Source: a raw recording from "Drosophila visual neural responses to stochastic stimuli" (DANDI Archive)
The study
The authors changed ion channel expression in single neuron types of the fly's motion-detection circuit, to ask how the timing of excitatory and inhibitory inputs bears on the speed tuning of motion detection. Tm3 neurons are excitatory medulla inputs to T4, the direction-selective cells for light edges.

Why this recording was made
It is one of many two-photon recordings of neurons in this circuit during visual stimulation, from manipulated and control flies. This living female Drosophila carries RNAi against the potassium channel slowpoke in Tm3 (Tm3_GC6f_sloRNAi). One greyscale panel shows GCaMP6f in Tm3 in the optic lobe (excitation 930 nm), brighter as calcium rises. The clip was not chosen for its content. It runs 0 to 59.69 s, 195 frames about 0.31 s apart, each the average of 4 raw frames (2173-2952 of 11577), so faster changes are blurred. Times assume 13 Hz; a 3 Hz header entry is taken as an error. Which stimulus was shown, and when, is not stored. Horizontal stripes or uniform flicker are probably stray stimulus light. Frames appear already motion-corrected, which can leave black margins or jumps; 1 px smoothing, fixed contrast, no bleaching correction. No scale; orientation may be rotated or mirrored.

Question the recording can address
Does Tm3 fluorescence change during the minute, and if so where, when, and together or separately across the field?

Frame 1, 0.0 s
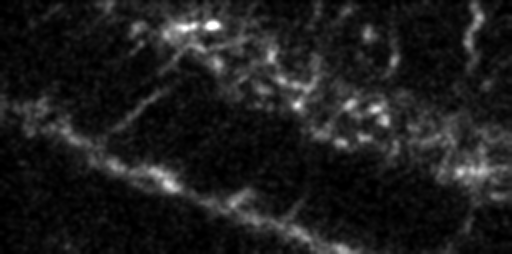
Tm3 neurons carry light-increment signals through the medulla. They gather input, largely from L1 and L5, in the outer layers, spreading over several columns rather than belonging to one [PMC4496578, PMC5435463]. Each sends an axon inward to M9-10, where it excites T4 dendrites, and on to the lobula. T4 computes direction by comparing inputs with different timing, so Tm3's kinetics matter. Slowpoke is a calcium-activated potassium (BK) channel that helps repolarise cells after depolarisation and calcium entry. Knocking it down could alter the size or duration of Tm3 responses, though one manipulated fly cannot show that. GCaMP6f follows calcium as a slower proxy for voltage, and averaging blurs it further.

Here Tm3 arbors form two layers: a broad, patchy band of bright swellings, probably synaptic varicosities, and a thinner, more continuous band, with fine neurites between them. A control fly with the same arrangement shows cell bodies beyond the thin layer and long parallel axons leaving the broad one. The thin layer is therefore probably the outermost arbor and the broad layer a deeper one, both mainly receiving input, with the T4-contacting terminals out of view. A few swellings at one end of the broad band far outshine their neighbours, through more calcium, more indicator or better focus; this frame gives only a starting level.

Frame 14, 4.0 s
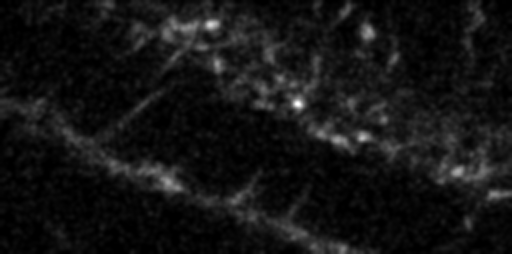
Tm3 calcium falls across most of the arbor between 3.4 and 4.0 s, after 3.4 s at a raised, flickering level. Within two frames the varicosity cluster along the broad layer, the brightest end swellings and the thin layer each lose about 40% of their signal, and a process on the broad layer's far side, which began to fade at 3.4 s, loses about half. Excitatory drive has probably dropped across many columns at once. Two other slowpoke-RNAi flies imaged over the same stretch of the session dim at the same moment, so the trigger is probably the visual stimulus.

A minority does not follow. A varicosity at the broad layer's edge facing the gap, called here the gap-edge varicosity, holds its level, and an isolated swelling outside the layer has brightened since 3.1 s. These steady structures show that focus was not simply lost and that stray light cannot explain the fall. They could belong to compartments receiving little of the drive, or to fibres with high resting fluorescence. Neurites crossing the gap dim with the layers.

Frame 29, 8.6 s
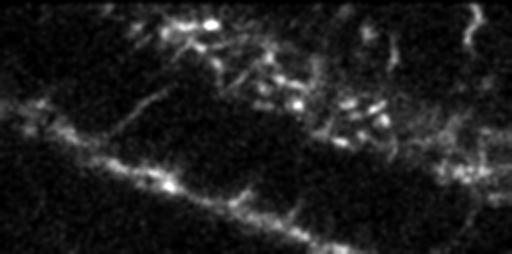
Tm3 calcium climbs back in both layers, starting at 8.0 to 8.3 s after about 4 s at a low level. By 8.6 s the varicosity cluster is about 2.4 times as bright as at 8.0 s, the far-side process has also more than doubled, and the thin layer and end swellings gain 50 to 60%. Such a rise within 0.6 s, in both layers at once, fits renewed excitation of Tm3 cells in many columns. Two other RNAi flies at the same point in the session brighten within a frame or so of it, so a shared stimulus, rather than this fly's own activity, probably drives it.

The gap-edge varicosity and the isolated swelling change by less than 10%, and the gap stays dark, which argues against a flash of stray light. Neurites within the broad layer and beyond it become easier to trace because more signal fills the same processes, in the same places, not because new tissue has come into view. Nothing here isolates an effect of losing slowpoke.

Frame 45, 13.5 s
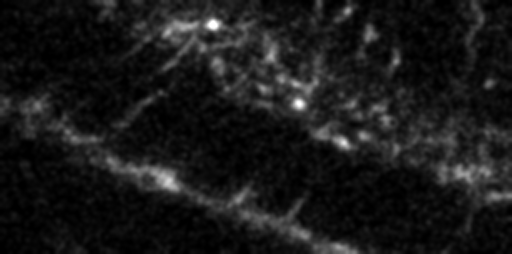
Tm3 calcium stays raised for about 5 s after 8.3 s, then falls in both arbor layers between 13.2 and 13.5 s. The cluster loses about a third of its signal within that one frame, and the zigzag of neurite and swellings in the broad layer dims with it. GCaMP6f could follow an abrupt loss of excitation this quickly, whereas bleaching would be gradual. A shallow dip at 12.9 s came first, but it also took in the gap-edge varicosity and the isolated swelling and was gone a frame later, so it was not specific to responding arbors.

The fall repeats the pattern at 4.0 s: responding arbors fade together while the gap-edge varicosity brightens briefly and the isolated swelling holds. Recurrence of the same division suggests two stable classes of structure, one following the drive and one largely not. The same end of the raised phase appears in two other flies at this point in the session, so a repeating stimulus is the better explanation; slowpoke's effect remains unresolved.

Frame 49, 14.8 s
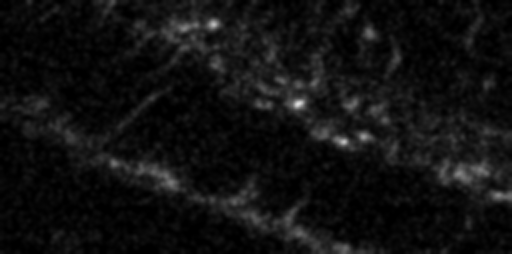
Tm3 calcium completes its fall over this 1.3 s. Both layers dip at 13.8 s, partly recover at 14.2 s and are lowest at 14.8 s. The end swelling loses nearly half its signal and the thin layer about a third. With excitation gone, pumps and buffers are probably clearing what entered during the raised phase, and the indicator's own decay adds to the tail. Two other RNAi flies settle similarly over the same second or so, so the unevenness need not be drift.

The gap-edge varicosity stays among the brightest structures, but by 14.8 s it too has lost about a quarter of its brief peak, as has the isolated swelling. The last step is therefore partly shared by all structures, which a small loss of focus or out-of-focus light from dimming neighbours could produce. The fall's time course alone cannot reveal slower repolarisation from slowpoke loss.

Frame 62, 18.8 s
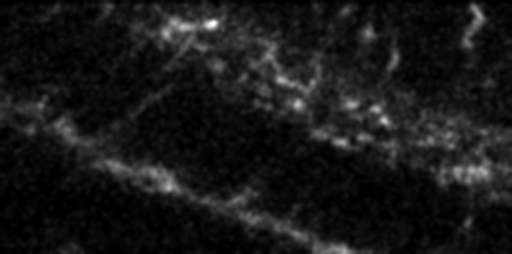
Tm3 calcium reaches its lowest level near 17.5 s, then rises in both layers and is well on its way to the raised level by 18.8 s. The varicosity cluster nearly triples from its low. This second rise comes about 10 s after the one near 8.6 s, matching the spacing of the two falls, and two other RNAi flies rise at the same moment. A repeating light stimulus that excites Tm3 across many columns is therefore likely, although two cycles alone would be weak evidence.

The recovery is slightly staggered. The far-side process and the end swellings gain by 18.2 s, when the thin layer has hardly changed, and the thin layer follows at 18.5 to 18.8 s. A lag of about one frame may reflect real differences between compartments or only noise on dim structures. The gap-edge varicosity and the isolated swelling vary without following this rise, so the low phase again separates responding arbors from weakly responding ones.

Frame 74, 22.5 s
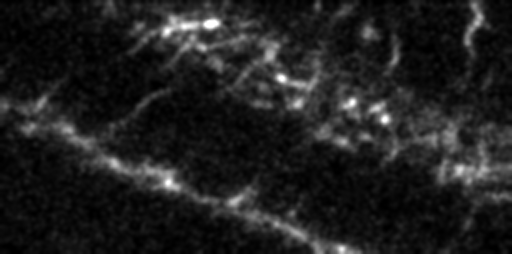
Tm3 calcium completes its rise by 19.1 s and stays raised through 22.5 s, with 10 to 25% fluctuations from frame to frame. Continuing excitation in many columns could hold calcium up like this, much as in the earlier phase from 8.6 s. The fluctuations resemble those of two other flies at the same moments, so many are tied to the session's timing rather than to this fly's brain. Since weakly responding structures share some of them, they cannot all be read as calcium transients.

Fine neurites stand out better than in the low phase because raised signal fills them. Oblique processes leave the bright end of the broad layer, and others thread among its varicosities. The zigzag neurite's swelling is bright at 19.1 to 19.4 s and again at 22.5 s, weaker but still well above its low-phase level between.

The "long axon" is probably two neurites: its outer and inner stretches run parallel but offset.

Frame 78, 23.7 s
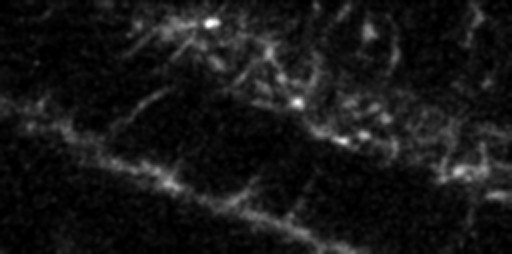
Tm3 calcium drops abruptly in both arbor layers between 23.4 and 23.7 s. In one frame the varicosity cluster, the zigzag neurite's swelling and the brightest knot of the thin layer each lose about 40%. The fall expected from a repeating rhythm has arrived: the falls at about 4.0, 13.5 and 23.7 s are 9.5 to 10 s apart. Other flies at the same point in the session fall within a frame or two, and control flies also show 10 s cycles. An external stimulus that withdraws excitation from Tm3 cells in many columns is therefore the most likely cause, with GCaMP6f following as calcium is cleared.

The gap-edge varicosity, already brightening at 23.4 s, stays bright, as does the isolated swelling; a brief brightening at the end of the raised phase has now accompanied each fall. It could be a small offset response in a separate compartment, or slight movement timed to the stimulus. The thin-layer branches dim with their layer.

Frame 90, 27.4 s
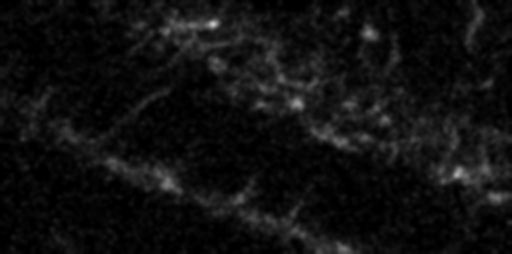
Tm3 calcium finishes most of its fall within about a second of 23.7 s, then sits low with a slight further sag and no rebound by 27.4 s. The drop is fast and its remainder small, as expected when excitation stops and calcium and the indicator relax toward rest. The thin layer becomes faint and broken because it now lies near the noise. Little in this interval requires slow drift in focus, and two other flies are similarly low at this stage.

The gap-edge varicosity stays brighter than its neighbours through 27.1 s, then weakens at 27.4 s, along with nearby gap-edge swellings and, slightly, the isolated swelling. Because structures that hardly follow the drive dip together in this frame, this is probably a momentary loss of focus or signal rather than a delayed response. The long axon's two stretches seem to line up at 25.5 s, but in so dim a frame that is weak evidence.

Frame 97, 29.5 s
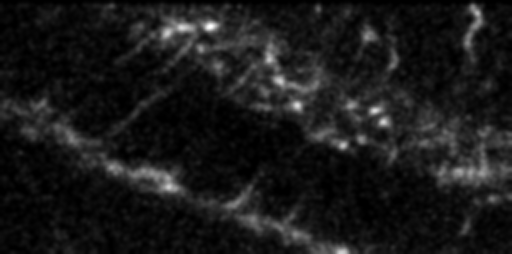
Tm3 calcium begins to rise again by 29.5 s, after a small bump at 28.3 to 28.6 s and a dip at 28.9 s. Rises now fall near 8.6, 18.8 and 29.5 s, about 10 s apart like the falls. This one is more gradual: at 29.5 s the responding arbors are still short of their earlier raised level. Two other flies also rise slowly and raggedly at this point in the session, which suggests that the stimulus itself started weakly.

The far-side process leads, already brighter at 28.9 to 29.2 s, followed by the varicosity cluster and zigzag swelling, while the end swellings and thin layer lag. A weak onset could expose such differences in gain or position between neurites. The 28.6 s bump is unlike the main rise because the gap-edge varicosity and isolated swelling brighten most, so it is less certain as a response. A small displacement exposes a dark margin but is too slight to explain the changes in brightness.

The long axon's stretches look offset and roughly parallel here, favouring two neurites.

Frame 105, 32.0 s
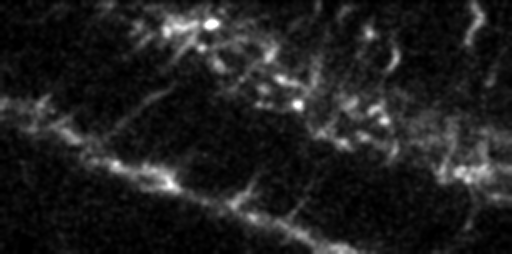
Tm3 calcium reaches its full raised level only at about 30.5 s, after slipping back at 29.8 to 30.2 s; it dips again at 31.1 s and is strong by 31.7 to 32.0 s. Continued excitation across many columns could hold it up. Two other flies show a similarly ragged start, with low points at about 30.2 and 31.1 to 31.4 s, so the unevenness follows the session's timing. If the rhythm holds, calcium should fall again near 33 to 34 s.

The dips are not purely responses. The gap-edge varicosity and the isolated swelling, which hardly follow the slow cycle, weaken with the responding arbors at 29.8 to 30.2 s and again around 31.1 to 31.4 s. A recording effect, or slight movement timed to the stimulus, probably adds to real fluctuations in calcium. The zigzag swelling eases only slightly at 32.0 s, and the fine neurites remain within their usual variation, so no change of depth is needed.

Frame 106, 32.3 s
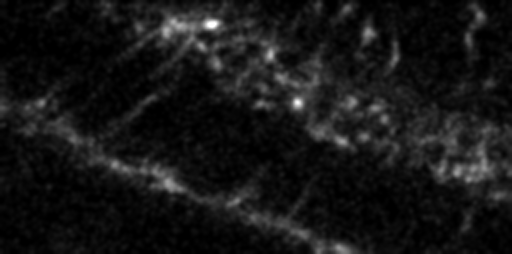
Tm3 calcium appears to drop across both layers within one 0.3 s frame. The varicosity cluster, the far-side process and the thin layer's brightest knot each lose about 40%, roughly the size of the periodic falls. The gap-edge varicosity and the isolated swelling lose only 15 to 20%, so whole-frame dimming or loss of focus explains at most part of the drop, and the rest is probably real. A pause in excitation could do this, although the speed is near the limit of GCaMP6f's decay. The drop comes slightly before the predicted 33 to 34 s, so it may be either the next periodic fall or another brief dip.

A fine straight neurite can be followed from the broad layer's bright end almost across the gap, probably one of the processes linking the layers. A single frame makes weak evidence that its visibility changed. The long axon's two stretches remain offset, still favouring two neurites.

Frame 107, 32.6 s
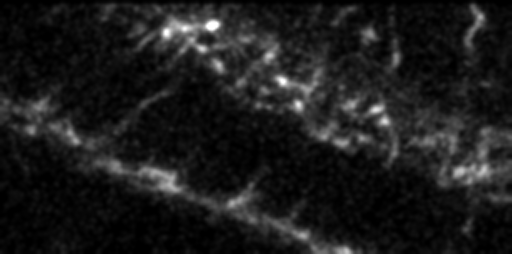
Tm3 calcium rebounds within one 0.3 s frame, so the drop at 32.3 s was a brief interruption and not the next periodic fall, which may still come at 33 to 34 s. The zigzag swelling and varicosity cluster regain nearly all they lost, and the thin layer's knot about half. Two other flies show a similar one-frame dip at 32.6 s, within a frame of this fly's. That makes a shared cause likely, such as a brief dark or low-contrast moment in a fluctuating stimulus that interrupted excitation of Tm3.

The gap-edge varicosity weakens slightly and the isolated swelling is unchanged while responding arbors brighten, so a general gain or focus change cannot account for the rebound. The curved and zigzag neurites stand out again because signal returns to processes that were already there. The straight neurite seen crossing the gap is less visible, but one dim process in one frame does not establish a change of depth.

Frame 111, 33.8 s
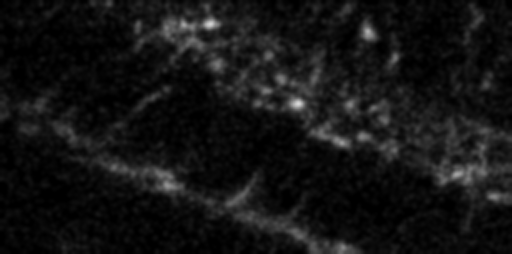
Tm3 calcium holds its raised level until 33.2 s, then falls over two frames in both arbor layers, on schedule for the roughly 10 s rhythm. The cluster and far-side process lose more than half their signal, and the zigzag swelling and thin layer about 45%. This fourth fall follows those near 4.0, 13.5 and 23.7 s, and two other flies fall at the same moment, which leaves little doubt that the rhythm is imposed from outside. A stimulus that stops exciting Tm3 cells in many columns would lower calcium on this timescale.

The same structures part ways again: the gap-edge varicosity drops only slightly and the isolated swelling brightens by 33.8 s. Neighbouring gap-edge swellings are also steadier than the rest, so weak responders form a strip along that side of the broad layer rather than one column. That pattern makes opposite light phases in different columns unlikely. The thin-layer branches dim with their layer.

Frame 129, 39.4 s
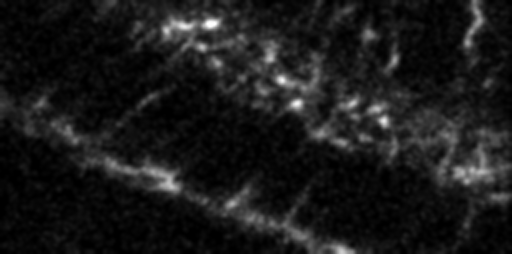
Tm3 calcium stays in a trough from about 35.7 to 38.2 s, then rises in both arbor layers between 38.5 and 39.7 s, the fourth rise about 10 s after the last. High and low phases each last roughly 4 to 6 s, so alternating stimulus and rest periods are a reasonable guess, and two other flies rise at this same point. Returning excitation would raise calcium in Tm3 cells of many columns, brightening the thin layer, the end swellings and the varicosity cluster together.

The rise is spread over about a second. The far-side process and the cluster are well up by 38.8 s, when the thin layer is still climbing, so any lead is only about one frame. The gap-edge varicosity and isolated swelling wander during this time without matching the rise. The long axon seems continuous in some dim frames and offset in bright ones; the offset seen when signal is strong is the better guide, so two neurites remain likely.

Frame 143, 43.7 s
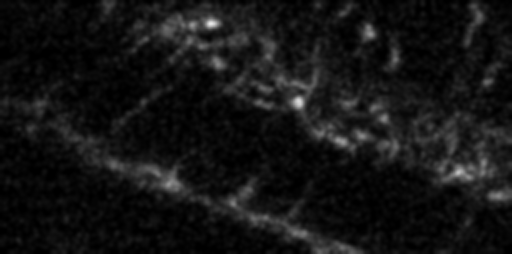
Tm3 calcium stays raised for about 4 s, strongest near 40.9 s, then falls in both arbor layers between 43.1 and 43.7 s. The cluster loses about 45%. This fifth fall keeps the roughly 10 s spacing and again matches other flies at the same point in the session, as expected if a stimulus that excites Tm3 in many columns ends. A dip at 42.2 s also occurs in those flies, but here the weakly responding structures dip by the same fraction, so it is not clearly a calcium event.

The zigzag swelling loses about half its signal and its shaft about a third, both staying visible. This small difference in one fall is weak evidence that calcium entry is concentrated in the varicosity. The gap-edge varicosity and the gap-edge swellings beyond it stay bright, as at earlier falls. Thin links seen near that varicosity may be real neurites, but nothing in this fall requires a change of depth.

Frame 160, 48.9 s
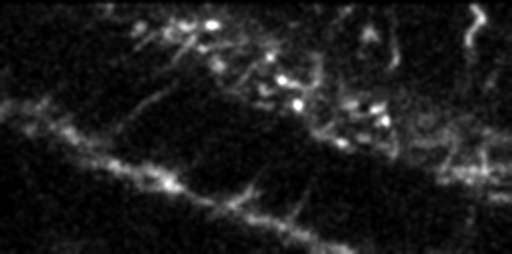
Tm3 calcium is lowest near 45.8 s, shows a small passing rise at 46.8 s, then jumps in both arbor layers between 48.3 and 48.9 s. This fifth recovery keeps the roughly 10 s rhythm and coincides with the rise in two other flies. Renewed excitation across many columns would let calcium enter and brighten GCaMP6f this quickly.

The varicosity cluster roughly triples from 48.0 s, the zigzag swelling gains about 2.4-fold, and its shaft and the thin layer's knot about double. Shaft and swelling therefore rise almost in proportion, which does not single out synaptic sites. Both thin-layer branches brighten with their layer.

The gap-edge varicosity and the isolated swelling also gain, by a quarter to a third, but this is modest beside the responding arbors and may include out-of-focus light from them. The 46.8 s bump is small and appears mainly in the broad layer's responding swellings; spontaneous activity or a little stray drive could cause it. Slowpoke's role remains untestable here.

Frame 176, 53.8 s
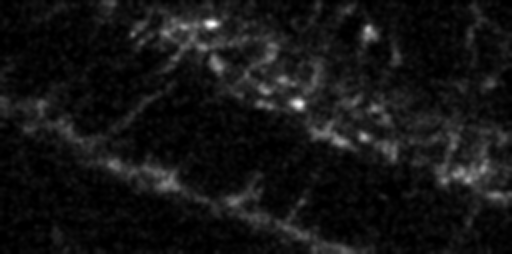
Tm3 calcium stays raised in both arbor layers for about 4 s, then falls between 53.2 and 53.8 s. This sixth fall again comes about 10 s after the last and coincides with those of other flies, as expected when a repeating stimulus stops exciting Tm3 in many columns. The cluster, the zigzag swelling and its shaft, the thin layer and the far-side process all dim, the far-side process by about two thirds. A shallow dip at 50.5 s also occurs in two other flies, but the weakly responding structures share it, so it is not clearly calcium.

The gap-edge varicosity loses its gain by 49.8 s, then brightens at 53.2 to 53.5 s as the raised phase ends, together with the isolated swelling and a neighbouring gap-edge swelling. This brief brightening has come with every fall. A small response to stimulus offset in a separate compartment, or slight movement timed to it, could explain it; opposite light phases in one column would not produce it along the whole strip.

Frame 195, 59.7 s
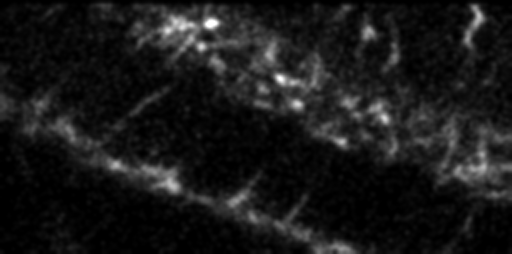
Tm3 calcium is lowest at about 56.9 to 57.5 s, then rises in both arbor layers from 58.5 s, dips at 59.1 s and reaches much of its usual raised level by 59.7 s. This sixth recovery keeps the roughly 10 s spacing. Like the third, it is slow and interrupted, and two other flies show the same hesitation, so the stimulus probably begins weakly in this cycle too. The brightest end swelling gains first, by 57.8 s; the varicosity cluster and far-side process follow at 58.5 s, and the thin layer climbs through 59.4 s.

The gap-edge varicosity holds through the trough, weakens at 58.2 s and then recovers, while a neighbouring gap-edge swelling fades and returns. Neither follows the rise closely.

Over the minute, then, most Tm3 arbors brighten and dim together, while a strip along the gap-facing edge and an isolated swelling change little. Matching timing in other flies points to a stimulus-driven calcium rhythm rather than movement. What slowpoke loss changes would need the stimulus record and matched control flies.

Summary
Tm3 neurons carry light-increment signals through the medulla and excite T4, which computes the direction of moving light edges. GCaMP6f reports their calcium as a slow proxy for voltage. Here Tm3 arbors form a broad layer of varicosities and a thinner, more continuous layer, with fine neurites between them; by comparison with a control fly these are probably outer, input-receiving arbors.

Most arbors in both layers alternated between raised and low calcium with a period of 10.0 s. Signal fell near 4.0, 13.5, 23.7, 33.8, 43.7 and 53.8 s and rose near 8.6, 18.8, 29.5 to 30.5, 39.1, 48.9 and 59.7 s, each phase lasting about 5 s. Responding arbors roughly doubled in the raised phase. The cycle accounts for about 80% of the variation in the brighter arbors. The gap-edge varicosity, its neighbours along that edge and the isolated swelling rose by only about 10%.

The rhythm is almost certainly stimulus-driven. All six recordings examined, including two control flies, show a 10 s period, and two other RNAi flies imaged over the same stretch of the session rise and fall at the same moments. Movement was slight, and the same neurites appear equally sharp in raised and low phases.

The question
Yes. Tm3 fluorescence clearly changed during the minute, in both layers, with six falls and six rises about 10 s apart, if the 13 Hz timing is right. Most arbors changed together to within about a frame; the far-side process led slightly, by 0.3 s on average. The exception is spatial: a continuous strip along the broad layer's gap-facing edge, and an isolated swelling, stayed nearly steady and brightened briefly, by 5 to 35% above their low-phase level, around each fall. Steady structures beside strongly changing ones, and dark corners that barely change, rule out stray light or defocus as the main cause. Brief dips are mixed: that at 32.3 s is mostly specific to responding arbors and recurs within a frame in two other flies, whereas those near 30.2, 42.2 and 50.5 s are shared by weakly responding structures. Which stimulus was shown, and slowpoke's effect, remain unknown.

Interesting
First, the weakly responding strip follows the layer's edge across columns, and a control fly shows a similar strip, so it is unlikely to reflect opposite light phases or slowpoke loss. It may be a compartment receiving little drive, or neurites with high resting fluorescence; confidence is moderate. Labelling single Tm3 cells with a calcium-insensitive red marker would test it.

Second, raised phases lasted about 5 s, whereas Tm3 step responses are classed as transient [PMC12672718]. Controls show phases just as long, so prolonged depolarisation after slowpoke loss is not needed; continuing, fluctuating stimulation is likelier, with moderate to high confidence. Falls also look about as fast in controls, though two flies cannot exclude a small effect. Identical stimuli in more flies, with voltage imaging, would test it.

Third, the zigzag neurite's swelling and shaft rose by nearly the same factor, about 1.9, over the minute, so calcium was not visibly concentrated at the swelling. Faster imaging with a presynaptic label could still reveal local entry.

